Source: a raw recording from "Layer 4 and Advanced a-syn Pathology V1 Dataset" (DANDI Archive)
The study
Alpha-synuclein preformed fibrils, which seed Lewy-like aggregates, were injected into mouse primary visual cortex (V1). Neuronal calcium was then imaged in vivo, in layer 4 (Scnn1a-Cre:GCaMP8s mice, 3-6 months after injection) and at an advanced stage of pathology (Thy1-jRGECO1a mice, 11-13 months).

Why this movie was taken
It is a visual stimulation run (labelled DG, read as drifting gratings) in live mouse 1157, 3 months after injection. The file does not say whether this mouse got fibrils or was a control, and stimulus times are not stored. Two-photon imaging of GCaMP8s, mainly in layer 4 excitatory neurons; it brightens when they fire and does not label aggregates. Left: fluorescence, fixed contrast. Right: same field, dF/F above each pixel's 30th percentile in this clip, black 0% to white +75%; fine speckle is noise, embossed edges are tissue motion. Recorded at 10 Hz, 4 raw frames averaged per movie frame (0.4 s); 150 frames, 0-59.6 s, an excerpt (raw frames 40-639 of 1500). Rigidly aligned, smoothed; bleaching not corrected. Spatial scale not recorded; the picture may be rotated or mirrored.

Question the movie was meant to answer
Which cells in this field change in calcium signal during the run, when, and are the changes shared or independent between cells?

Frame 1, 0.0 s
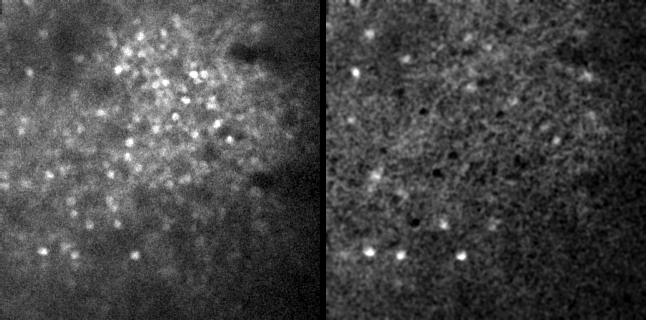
The field holds layer 4 excitatory neurons of V1, the main cortical recipients of visual input from the thalamus. When a neuron fires, calcium enters through voltage-gated channels and GCaMP8s brightens within tens of milliseconds, then fades over a few hundred, so each 0.4 s frame sums a short stretch of spiking. The run probes which neurons gratings might recruit, each probably through its own orientation and position preference, and whether fibril-seeded pathology alters this. The sensor cannot show aggregates, and this mouse's treatment is unknown.

Labelled somata crowd into one dense patch and thin out around it, over a haze probably made of neuropil and out-of-focus cells; the dark gaps are probably blood vessels. Activity is already sparse and selective: three well-separated somata beyond the dense patch, and another isolated one, stand far above their own baselines, with a few weaker cells. Most of the bright somata in the patch barely register in dF/F, so their resting brightness reflects sensor expression or steady calcium more than a current transient. A few somata sit darker than their surroundings, near or below baseline, so they probably fire more later. The mild, widespread elevation could be shared neuropil activity, but uncorrected bleaching and the low-percentile baseline would also produce it.

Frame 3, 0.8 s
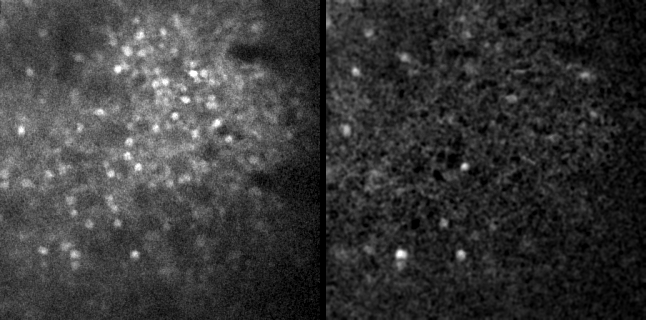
Layer 4 activity is passing between individual neurons rather than rising and falling together. Of the three active somata beyond the dense patch, one loses about two-thirds of its response over 0.8 s, while the middle one and the third hold nearly steady once the falling local background is discounted. A dimmer spot directly beside the middle soma has risen, probably a second neuron. A soma at the patch's lower margin climbs in two steps from near baseline, another at the field's edge is faint at 0.4 s and clear at 0.8 s, and one inside the patch peaks midway and is already fading. Such staggered timing fits separate spike bursts ending or beginning, with fading set by calcium clearance and sensor kinetics. Different tuning or spontaneous firing could each produce this.

The diffuse signal has meanwhile fallen across the field. That is fast for bleaching alone, so waning shared neuropil activity is plausible, although slight tissue movement, seen as embossed streaks in the patch, could contribute.

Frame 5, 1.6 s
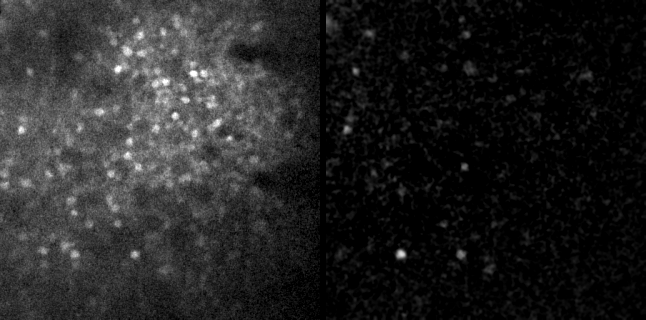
The layer 4 population has lost most of its shared signal, while a few neurons stay active on their own schedules. The diffuse dF/F falls only modestly to 1.2 s, then collapses within the next 0.4 s across patch and surround. Bleaching is too gradual to explain that step. The loss is close to 10% nearly everywhere and scales with resting brightness, small over the dark vessel-like gaps, so added stray light is an unlikely cause. A synchronous drop in neuropil activity is plausible, perhaps from reduced thalamic or recurrent drive, but a change in laser power or a small focus shift could also produce it, and without stimulus times I cannot tie it to a grating ending.

Against this darker background, the middle soma beyond the dense patch remains strongly elevated, so it is probably still firing, while the spot beside it has faded by 1.2 s, supporting a separate source. The soma at the patch's lower margin holds through 1.2 s and then dips, but still stands about a third above its baseline, so much of its apparent fall is the lost background rather than an end to firing. The neuron at the field's edge stays active. No new strong responder appears.

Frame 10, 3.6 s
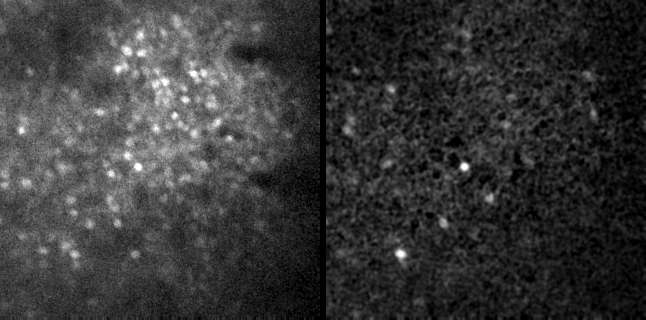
Individual layer 4 neurons are being recruited and dropped on separate schedules. The soma at the patch's lower margin, which had only dipped, climbs again from 1.6 to 2.4 s and stays high through 3.6 s. Sustained elevation outlasts GCaMP8s decay, so it is probably firing repeatedly. The middle soma beyond the patch dips at 2.0-2.4 s and recovers, while the third falls to baseline. The edge neuron peaks near 2.0 s, then weakens. Other, more modest responders appear: one below the patch and one to its side from about 2.4 s, and another just below the lower-margin soma, clearest at 3.6 s. Different tuning or spontaneous bursts could explain this staggering.

The diffuse signal partly recovers by 2.4 s, changes little to 3.2 s, then jumps at 3.6 s. This reversal rules out bleaching as the main cause of the earlier drop. The jump is uneven, strong over part of the patch and the tissue beside it and weak elsewhere, which a change in laser power would not produce. Shared neuropil activity is plausible, but several somata turn dimmer than their surroundings and some lose definition at the same moment, so slight tissue or focus movement may contribute.

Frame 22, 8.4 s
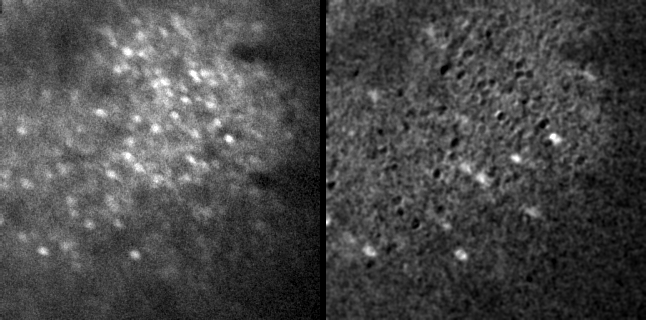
Layer 4 activity is being handed from one set of neurons to another. A soma at the patch's flank, beside a small dark gap, begins rising at 4.4 s, is strongly active by 6.0 s and stays so through 7.6 s, outlasting GCaMP8s decay and so probably firing repeatedly. Meanwhile the lower-margin soma weakens gradually after a peak at 4.8 s, to about half by 7.6 s. Beyond the patch, the long-active middle soma fades by 6.0 s as the somata on either side of it rise and persist. Another isolated neuron peaks from 5.2 to 6.8 s, then declines. Changing grating drive could explain this, but so could spontaneous bursts. One soma at the lower margin stays below baseline through 7.6 s, so it is probably more active later.

At 8.4 s somata smear along one diagonal and dark pits appear beside them, so the brain has moved, probably with the animal. The two new bright spots along the lower margin and the diffuse rise therefore cannot yet be called firing.

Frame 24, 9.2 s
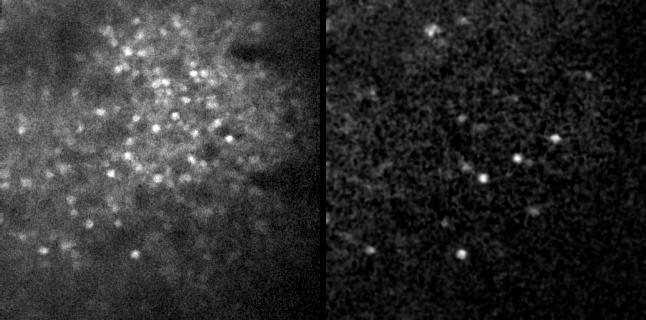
A group of layer 4 neurons has been recruited together. By 8.8 s the tissue has settled, and both doubtful spots along the patch's lower margin have become compact, round somata, so they were real activity. The brighter one, a second nearer the flank and a weaker soma below the patch all rise at 8.4 s and peak at 8.8 s, as expected of shared drive. They then part: the two margin somata stay strong at 9.2 s while the one below the patch falls by half. The previously active lower-margin soma looks dimmer at 9.2 s, but mainly because the background around it falls. The flank soma and the isolated neuron beyond the patch stay high, probably through continued spiking. A soma at the patch's far edge, climbing since 8.4 s, stands out most at 9.2 s, while two weaker ones inside the patch are visible from 8.8 s.

The diffuse signal eases at 8.8 s and collapses by 9.2 s. Because it outlasts the smearing, in-plane movement alone does not explain it. Neuropil activity tied to movement or arousal, known to affect V1, is possible, as is a slower return of focal depth.

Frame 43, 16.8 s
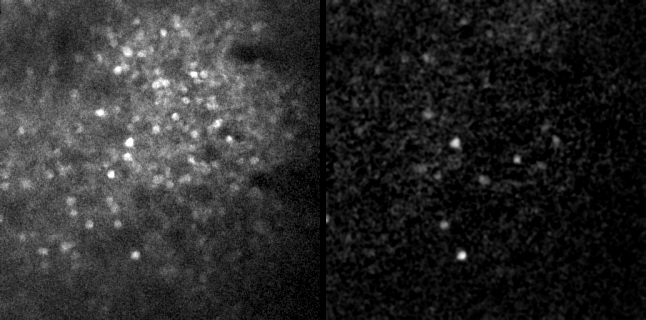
Layer 4 neurons are turning over again, and one returns with a regular beat. The bright lower-margin soma and its companion nearer the flank both approach background by 10.4 s. The companion bursts again at 12.4–13.2 s and 16.4–16.8 s, so its bursts since 8.4 s start about 4 s apart. The bright soma joins more weakly each time. Repeated grating presentations would produce such a rhythm; spontaneous bursts seldom keep time. The flank soma shares the 12.8 s peak but is also active at 10.4 and 15.6 s without that companion, so their overlap is only partial.

On the patch's opposite side, a newly recruited soma rises from 10.8 s and then stays modestly elevated. A distant neuron beyond the patch peaks near 13.2 s. The isolated neuron weakens, then jumps at 14.8 s; a neuron between it and the patch, active at 10.0–12.4 s, fades and jumps with it, reaching its own strongest response at 15.6 s. Both are waning differently by 16.8 s, the in-between cell faster.

The diffuse signal is low near 11.2 and 13.6 s and raised from 12.0 to 13.2 s, so a shared surge accompanies the 12.8 s burst, though the 14.8 s jump comes without a comparable one.

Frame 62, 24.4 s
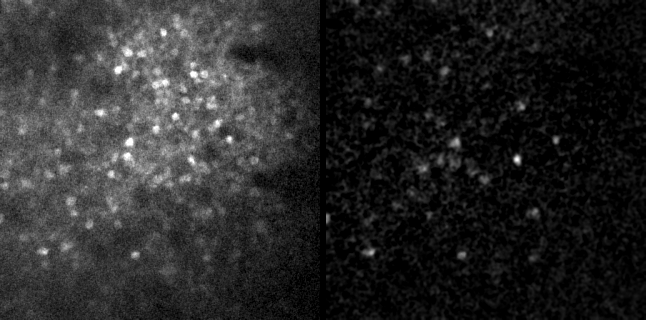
Layer 4 neurons briefly converge, then separate again. At 20.8 s three somata peak together: the companion at the lower margin, the soma on the patch's opposite side and the isolated neuron. A fourth, inside the patch between the first two, flares with them and has largely faded by 22.0 s. The diffuse signal is already high at 19.2 s, when the companion is near baseline and a different patch soma and the neuron between patch and isolated cell are elevated. A field-wide rise therefore does not simply lift every cell, although common drive may contribute to the overlap.

The diffuse signal collapses by 22.0 s, but the opposite-side and isolated neurons stay elevated. By 24.4 s the companion is strongly active again while the isolated neuron wanes; a soma below the patch and one beyond it brighten at the same moment. The flank soma, quiet during the 20.8 s burst, returns too, so its coupling to the companion is partial. Apart from an extra burst at 18.4 s, the companion's onsets, near 20.0 and 24.4 s, extend its 4 s rhythm, which favours repeated stimulation over spontaneous firing. The fainter cluster near the opposite-side soma remains uncertain.

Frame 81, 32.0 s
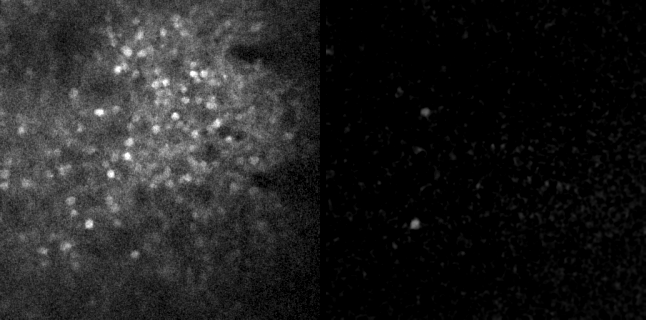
Layer 4 activity moves out of the dense patch into a few scattered neurons, with one brief return before most of the population goes quiet at 32.0 s. The group active at 24.4 s disperses first: the flank soma is near baseline by 25.6 s, the companion by 26.0–26.4 s, and the opposite-side soma weakens too. Then, 4 s after the last burst, the lower margin fires again: at 28.4–29.2 s the companion, the bright lower-margin soma and the soma below the patch rise together, the isolated neuron with them. All four peak near 28.4–28.8 s and the margin cells are back near baseline by 30.0 s, while the isolated neuron decays more slowly. Shared, stimulus-timed drive is the likeliest cause.

A neuron beyond the patch, silent through 28.4 s, is strongly active from 29.2 s, peaks near 31.2 s and is waning at 32.0 s. Another flickers at 28.8 s and bursts at 30.4–31.2 s, while a third stays modestly elevated from 26.4 s. These unequal durations probably reflect short bursts in one cell and repeated spiking in others.

The diffuse signal falls by 29.6 s, partly rebounds, then reaches a very low level at 32.0 s. Reduced shared drive is plausible, perhaps between stimuli, but slow bleaching or focal drift may contribute.

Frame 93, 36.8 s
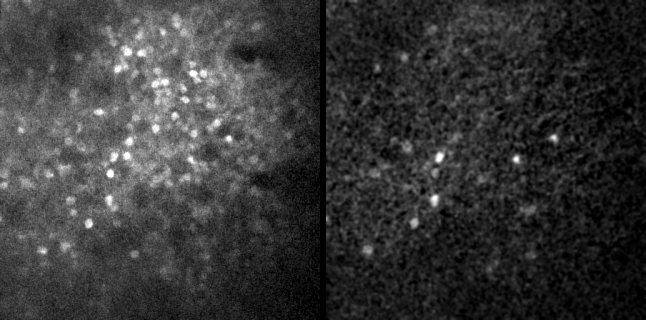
Layer 4 goes from near-silence to a new round of recruitment. The neuron beyond the patch that seemed to be waning at 32.0 s brightens again at 32.8 s, reaches its strongest response at 34.0 s and stays elevated, more weakly, through 36.8 s, so it is probably firing repeatedly. The lower-margin companion flares at 32.4–32.8 s, is nearly silent by 33.6 s and returns at 36.4–36.8 s: short bursts with calcium cleared between them, again 4 s apart. The flank soma is only weak at that first flare, builds from 35.2 s before the companion returns, and overlaps it from 36.4 s, again partial coupling.

Between 36.4 and 36.8 s two neurons, one at the patch's opposite side and one beyond it, switch on together from near baseline, while two patch somata active since 36.0 s persist modestly.

The diffuse signal climbs from 35.2 s, most steeply at the end, which argues against bleaching for the 32.0 s low. Because the surge falls on the companion's beat, a grating onset could supply shared drive; arousal could as well, and slight embossing leaves room for movement.

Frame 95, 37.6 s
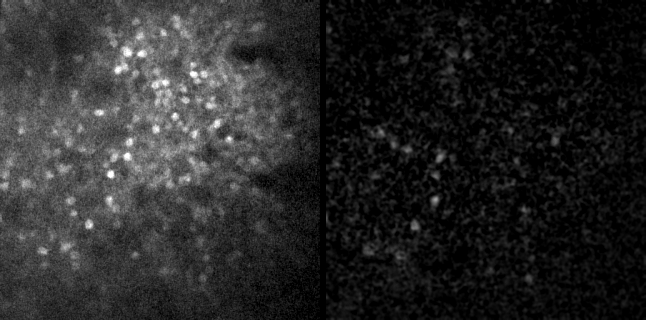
The new round of layer 4 recruitment is brief: shared activity and the strongest responders subside together, but at unequal rates. The lower-margin companion drops sharply by 37.2 s and is near baseline at 37.6 s, as expected when a short burst ends and calcium is cleared. The flank soma declines more gradually and is still faintly elevated, so the two again overlap without matching.

The opposite-side soma and the one beyond it, which switched on together, largely hold through 37.2 s and then weaken together. The one beyond stays clearer, probably with residual spiking. Similar tuning could link this pair. A neuron between them rises slightly at 37.2 s before fading.

The diffuse signal falls in two quick steps, reversing the preceding climb, so a transient surge of neuropil drive is plausible. Several faint somata emerge at 37.6 s beside the opposite-side soma and inside the patch, but a small focal shift could expose them, and could also deepen the field-wide drop.

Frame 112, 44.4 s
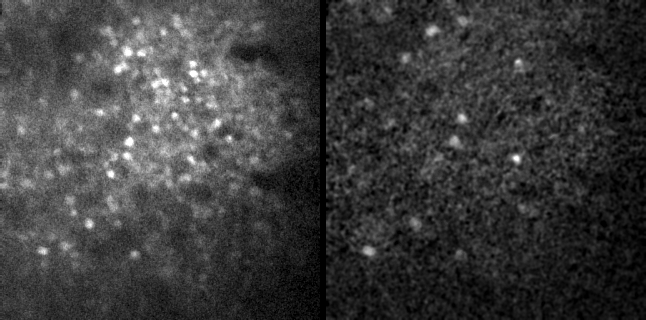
Layer 4 activity passes between neurons again, then several more join as the shared signal surges. At 38.8 s the diffuse signal almost vanishes, yet a soma on the side of the patch facing the scattered neurons fires strongly. It stays high at 40.0 s, then fades stepwise into background by 44.4 s, so it does not depend on field-wide drive.

On the 4 s beat, the lower-margin companion, the bright lower-margin soma and the soma below the patch rise together at 40.4–41.2 s, more modestly than before. A soma at the patch's far edge rises from 40.8 s and persists, joined by a neighbour from 42.0 s. A soma inside the patch switches on sharply between 41.2 and 41.6 s, holds through 43.2 s, probably by repeated spiking, then dims even as the background climbs. A nearby soma is active at 40.8 s, weaker at 42.0 s and back by 44.4 s, so these neighbours are not locked together.

At 44.4 s, one beat later, the companion flares strongly, with another patch soma and one far beyond the patch. Grating-evoked drive fits this timing best; arousal could add to the surge, and a focal shift remains possible.

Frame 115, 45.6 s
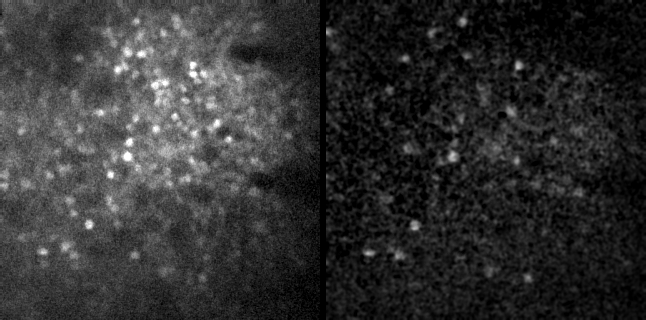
Layer 4 activity is being handed between immediate neighbours while the shared surge subsides. At the patch edge facing the scattered neurons, two somata stay strong through 44.8 s and then fade almost to background. A third, touching one of them, switches on at 45.2 s and persists, and raw fluorescence shows the same exchange between the adjacent pair. Neighbouring cells with different tuning could do this, as could independent bursts. The patch's strongest soma, the lower-margin companion, peaks at 44.8 s and then falls over about a second, the same short time course as its earlier bursts.

Beyond the patch, one neuron strengthens from 45.2 s, and a soma near another active cell appears at 45.6 s with two fainter, more distant ones. These rise as the diffuse signal falls, so they do not depend on a field-wide surge. Inside the patch a blurred glow persists from 45.2 s, probably local neuropil or out-of-focus cells. A new spot there at 45.6 s borders a dark pit, so slight movement may contribute.

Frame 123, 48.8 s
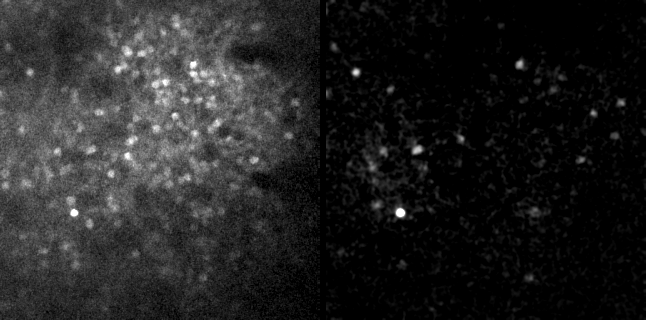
Layer 4 activity is handed over again, and for once the shared signal has a local focus. The patch-edge soma facing the scattered neurons stays strong through 46.0 s, then fades. Near 47.2 s several cells jump together: one on the patch's opposite side, an outer one beyond it that flares fastest, a distant neuron, and a cluster of cells and surrounding neuropil near a dark, probably vascular gap. The cluster then fades as the wider diffuse signal collapses by 48.8 s, and the first two have roughly halved by then, still above baseline. A faint glow remains around the scattered neurons. Being uneven, this is hard to blame on laser power; locally shared input is plausible, though tilt or focal movement could contribute.

Beyond the patch, the scattered neuron that was strong at 34.0 s fades while its close neighbour climbs from 47.2 s to the interval's strongest response, still saturated at 48.8 s. The distant neuron also persists. Both probably keep firing without field-wide drive. At 48.4 s the soma below the patch bursts on the 4 s beat but the companion stays silent, so those two cells are not always driven together; a stimulus to which only one is tuned would explain that.

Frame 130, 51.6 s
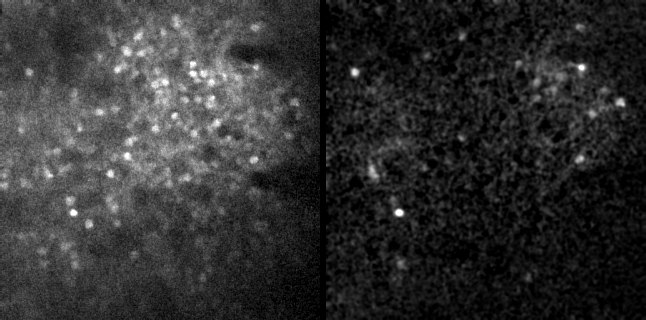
Layer 4 sinks into a quiet period and is then re-engaged, starting locally. From 49.2 to 50.8 s the shared signal nearly vanishes, yet the scattered neuron that climbed from 47.2 s stays strongly active throughout, so it is probably spiking repeatedly without field-wide drive. The other distant neuron fades but stays above baseline, and several somata at the patch's edges persist only faintly.

Recruitment resumes at 50.8 s, when a soma among the scattered neurons switches on with a small surrounding glow, peaking at 51.2 s as the diffuse signal rises across the field. Tissue near the vascular gap brightens more than its surroundings, as it did at 47.2 s, which strengthens the case for locally shared input. A soma beside that gap, rising from 50.8 s, flares by 51.6 s, while patch-edge somata and the distant neuron recover. Other patch somata gain little beyond the background, so recruitment is selective. This return begins before the next 4 s beat is due, so a grating onset is not its obvious cause; arousal is possible, and a slight tissue shift may contribute.

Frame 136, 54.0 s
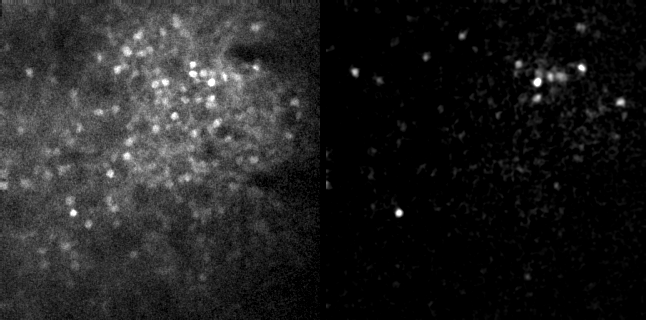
Layer 4 produces its clearest local co-activation so far: a cluster of neurons in the dense patch, near the vascular gap, is recruited together. After a brief dip at 52.0 s, when slight embossing suggests movement, glow around the gap returns at 52.4 s with two somata emerging. The shared signal peaks at that moment. By 52.8 s one soma is saturated, and a band beside it flares before separating into discrete spots, so several cells contribute. The shared signal collapses by 53.6 s, yet the cluster outlasts it and its somata also stand out in raw fluorescence. That makes a focus or laser artefact unlikely and supports locally shared input.

The onset falls on the 4 s beat: the lower-margin companion and the soma below the patch burst at 52.4–53.2 s too, so a grating engaging several tuned cells at once is a plausible trigger. The responses differ in length, however. The companion is back near baseline by 54.0 s, the band has weakened, and the strongest cluster soma remains high, probably through continued spiking. The gap-side soma was active beforehand. Elsewhere, the neuron that flared among the scattered cells is nearly gone by 52.4 s, and one distant neuron stays strongly active throughout, independent of both surge and collapse.

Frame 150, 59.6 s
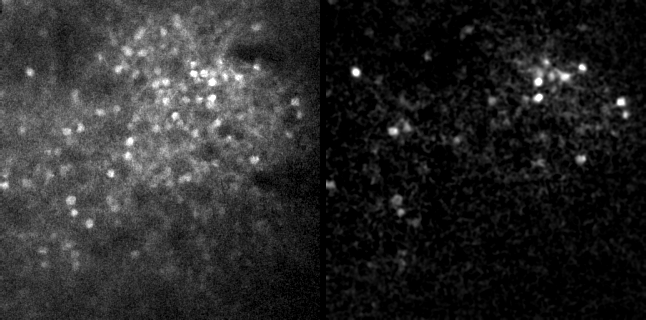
Layer 4 keeps one local group engaged while other neurons are recruited briefly around it. Near the vascular gap, the strongest soma stays high throughout, and its neighbour, weaker at 54.0 s, strengthens by 56.0 s, dips at 57.6 s and is strong again at 59.6 s. The gap-side soma and two neurons beyond the patch also stay high, one of them ending at its strongest. These elevations far outlast GCaMP8s decay, so repeated spiking is likely; the same somata were present in the plane before, so focal drift is at most a small contributor.

The shared signal rises by 56.0 s, collapses by 57.6 s and returns at 59.6 s, with the band beside the strongest soma strengthening on both rises. Around 55.6–56.8 s the companion, the bright lower-margin soma and the soma below the patch burst together once more, close to the 4 s beat. A patch-edge soma facing the scattered neurons peaks at 56.8 s, then decays to a trace by 58.8 s. A field-edge neuron instead appears at 57.6 s, as the surge collapses. The long-active scattered neuron finally wanes, while two adjacent scattered cells are clear at 59.6 s.

The excerpt therefore ends with partial sharing: a sustained local group, a few neurons on a stimulus-like beat, and others on individual schedules.

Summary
Layer 4 neurons in V1, the main cortical targets of visual thalamic input, admit calcium when they spike, and GCaMP8s reports it. Here activity is sparse and keeps changing hands: a few somata fire at a time, and nearly half of the brightest somata never rise 20% above baseline. From 0 to 7.6 s, scattered and patch-edge neurons burst on staggered schedules. Brain movement at 8.4 s obscures some changes, but two lower-margin somata and one below the patch prove truly active by 8.8 s. From then on these three burst on a 4.0 s cycle, with varying strength. The lower-margin companion nearest the flank responds in every cycle from 8.4 to 56.4 s except the one at 48.4 s. Around this beat other cells recur irregularly, with convergences at 20.8 and 28.8 s, near silence at 32.0 s and renewed recruitment by 36.8 s. From 52.4 s a group near a dark, probably vascular gap becomes active together, and its strongest members are still high at 59.6 s. Elevations lasting seconds outlive the sensor's decay, so they probably reflect repeated spiking. A diffuse signal rises and collapses throughout, probably mostly shared neuropil activity with some movement or focus change.

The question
The movie answers much of this. Which cells change, and when, is clear for strong responders: three scattered somata at 0.0 s, the lower-margin group every 4 s from 8.4 s, a few scattered neurons at 32.0 s, and the gap-side group with several distant cells at 59.6 s. Sharing is partial. The companion, the bright lower-margin soma and the soma below the patch rise together (correlation about 0.65 between the companion and each), and part of the diffuse signal follows the same beat. The flank soma is only loosely related, and many others keep their own schedules: neighbours exchange activity near 45.2 s, and a patch-edge soma fires at 38.8 s without the diffuse signal. The regular beat is strong indirect evidence that gratings drive the cyclic cells. Grating recordings from two other mice also contain neurons with a 4.0 s rhythm, whereas two spontaneous recordings, one from this mouse, show none as regular. Without stimulus times, the gratings' direction and exact onset remain unknown, and movement at 8.4 s makes some changes ambiguous. The movie cannot show whether fibrils altered anything.

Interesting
1. Three cells keep a 4 s beat, yet each varies from cycle to cycle: the bright lower-margin soma is strongest at 8.8, 28.8 and 56.4 s, and the companion skips 48.4 s while the soma below the patch fires. Gratings of changing direction on a 4 s cycle, seen by cells with different tuning, would explain this. I am confident of the rhythm and moderately confident of that cause. The stimulus log would test it directly; failing that, sorting the full run by cycle would show whether the response sequence repeats.

2. The gap-side tissue brightens at 47.2 and 51.2–51.6 s, before its somata become active together on the beat at 52.4 s and then stay active for over 7 s, outlasting it. This could mean shared thalamic or recurrent input, or similar tuning, followed by self-sustained or arousal-related firing. I am moderately confident the co-activation is real, but unsure of its cause. Neuropil-corrected correlations against distance over the full run would test it.

3. The diffuse signal collapses within 0.4–0.8 s (1.6, 9.2 and 53.6 s) while some somata stay active. Its steps scale with resting brightness, which argues against stray light, and several are uneven across the field, which argues against laser power. In layer 2/3 of mouse V1, neuropil responses to gratings and their stimulus-independent fluctuations are both coherent over at least 200 µm (PMC5519560), so shared neuropil is plausible, though focus shifts could contribute. Recording pupil and running alongside an activity-independent red reference would separate them.

